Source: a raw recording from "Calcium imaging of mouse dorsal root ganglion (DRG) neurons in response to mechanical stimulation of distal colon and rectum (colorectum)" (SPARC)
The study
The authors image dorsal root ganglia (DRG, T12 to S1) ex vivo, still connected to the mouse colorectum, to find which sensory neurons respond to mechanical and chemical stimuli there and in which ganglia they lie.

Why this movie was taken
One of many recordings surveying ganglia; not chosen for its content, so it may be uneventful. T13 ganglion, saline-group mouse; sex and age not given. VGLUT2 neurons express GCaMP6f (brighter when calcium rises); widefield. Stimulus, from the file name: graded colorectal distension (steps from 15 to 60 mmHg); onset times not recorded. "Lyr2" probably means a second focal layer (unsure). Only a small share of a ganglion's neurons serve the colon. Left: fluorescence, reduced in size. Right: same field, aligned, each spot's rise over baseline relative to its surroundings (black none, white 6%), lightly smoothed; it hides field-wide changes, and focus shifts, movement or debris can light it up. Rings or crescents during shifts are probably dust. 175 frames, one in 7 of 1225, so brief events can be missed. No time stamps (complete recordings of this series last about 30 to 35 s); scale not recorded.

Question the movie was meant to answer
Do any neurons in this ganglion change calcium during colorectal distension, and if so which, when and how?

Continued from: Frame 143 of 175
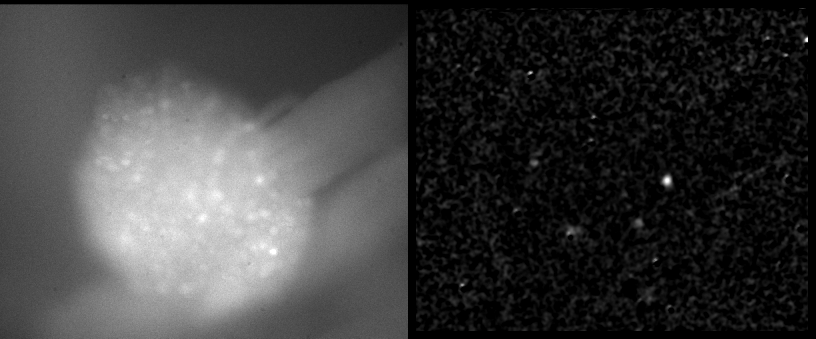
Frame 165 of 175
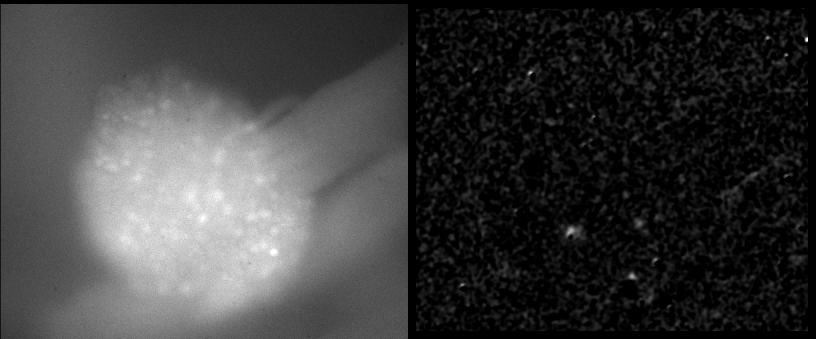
The neuron near the trunk has probably stopped firing, or slowed sharply, and is clearing its calcium. Its elevation holds with only slight decline for about another 2 s if the recording has the usual length, then falls and is almost gone within about 2 s more. The cell also dims in the raw view while its neighbours stay sharp, so defocus is less likely.

Two neurons active earlier are recruited again with no displacement of the ganglion. The compact lower neuron brightens from about frame 148 and climbs slowly, at the same place as its long elevation; the dark zone beneath it is where the broad neuron has sunk below its baseline. The lower central signal, at the site of the broad patch of the opening frames, stays near its first level for about 1.5 s, strengthens near frame 152 and then holds, as a blurred neuron would, though the fixed speck still cuts into it. The soma nearer the trunk neuron flashes near frames 154 and 164 and the flank neuron near 151 and 160, so both keep firing briefly. This activity follows the probable end of distension, which favours spontaneous trains.

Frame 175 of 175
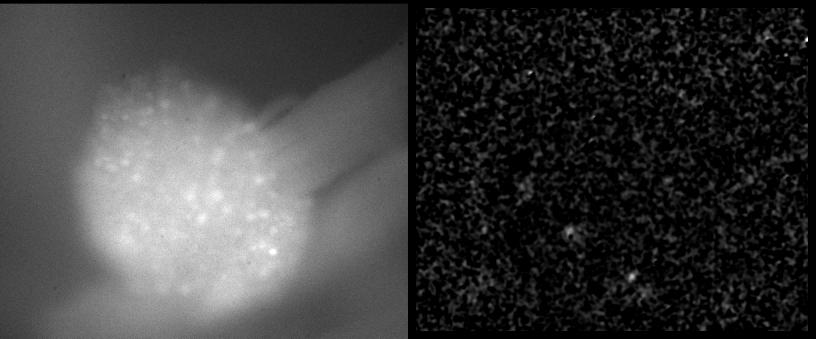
The compact lower neuron keeps its calcium raised and brightens slightly more toward the end, so it is probably still firing. The lower central neuron stays raised too, losing at most about a fifth of its signal over the last 2 s if the recording has the usual length, as continued sparse spiking would allow; the fixed speck still distorts its outline. The trunk neuron begins a third, weak rise: its fluorescence turns upward from about frame 167 and gains about 2% by the end, while the tissue is nearly still. A diffuse patch near the lower margin comes and goes and a faint one appears toward the opposite flank, too close to the noise, which increases in the last frame, to judge.

Overall, a few neurons changed calcium individually, some in brief regular transients and some for seconds, and several are active well after the last displacement of the ganglion. The synchronous brightenings were movement. That displacement probably shows when pressure was applied, and most activity does not follow it, so spontaneous firing fits best and no cell can be called a colon afferent with confidence.

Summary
Colon stretch opens mechanically gated channels in afferent endings. Spikes travel to the T13 ganglion, and calcium entering the soma brightens GCaMP6f. Times assume about 0.2 s per sampled frame.

The ganglion is displaced in four steps of growing size, at about frames 8 to 31, 40 to 64, 73 to 97 and 105 to 129. The later steps fall at the same frames in a second recording of this ganglion, and all four do in a distended L6 ganglion of another mouse; a ganglion under mucosal flow shows none. The published protocol uses four 5 s steps from 15 to 60 mmHg (PMC6513768), so the displacements probably mark the pressure steps.

Activity was of two kinds. Brief transients recurred in three neurons: one on the flank opposite the trunk about every 1.6 s for much of the movie, one in the body (near frames 11, 23, 35, 47, 88 and 103), and one near the centre (near 37, 63, 75, 101, 118, 126, 133, 143, 154 and 164). Single spikes could cause these. Elevations of seconds, probably repeated spiking, occurred in a neuron near the trunk (from the start to about frame 32, from about 88 to 163, and weakly from 167), a compact lower neuron (about 66 to 120 and again from 148), a lower central site (first frames and from 142) and a broad lower neuron (peak near 114). Synchronous brightening of many somata was movement.

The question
Partly. Several neurons changed calcium, but none followed the four probable pressure steps. The trunk neuron was active before the first step, fell during it, rose again before the fourth and outlasted it. The compact lower neuron rose between the second and third steps, stayed high through the next pause and faded during the fourth. The brief transients came both during steps and between them. These are best read as spontaneous activity. The best candidates for a distension response are the broad lower neuron and a faint neuron toward the opposite flank, which peaked early in the fourth, largest step and faded while it was held. Each did so once, the faint one began rising before the step, and focus was shifted then, so confidence is low. Pressure itself was not recorded in the movie.

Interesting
1. The flank neuron fires with nearly constant spacing, and a cell at the same place does so in the other recording of this ganglion. There the spacing shortens to about half during the fourth displacement; here the cell is out of focus then. It may be a spontaneously firing neuron that distension can speed up. Firing is fairly sure, modulation a guess. Test: all 1225 frames with refocusing, repeated 60 mmHg steps and a no-distension control.

2. The broad lower neuron rose and fell within one held step. In other work mesenteric splanchnic afferents often adapt rapidly and have noxious thresholds (PMC6288476), which would suit it; a coincident spontaneous train is as likely. Low confidence. Test: repeat the highest step and look for the same rise each time.

3. The ganglion's displacement grows with each step and returns between them, so it may serve as a record of colon pressure when none was logged. Fairly sure for timing, less for pressure. Test: record pressure and displacement together, and move the ganglion without distension to see whether traction alone excites neurons.

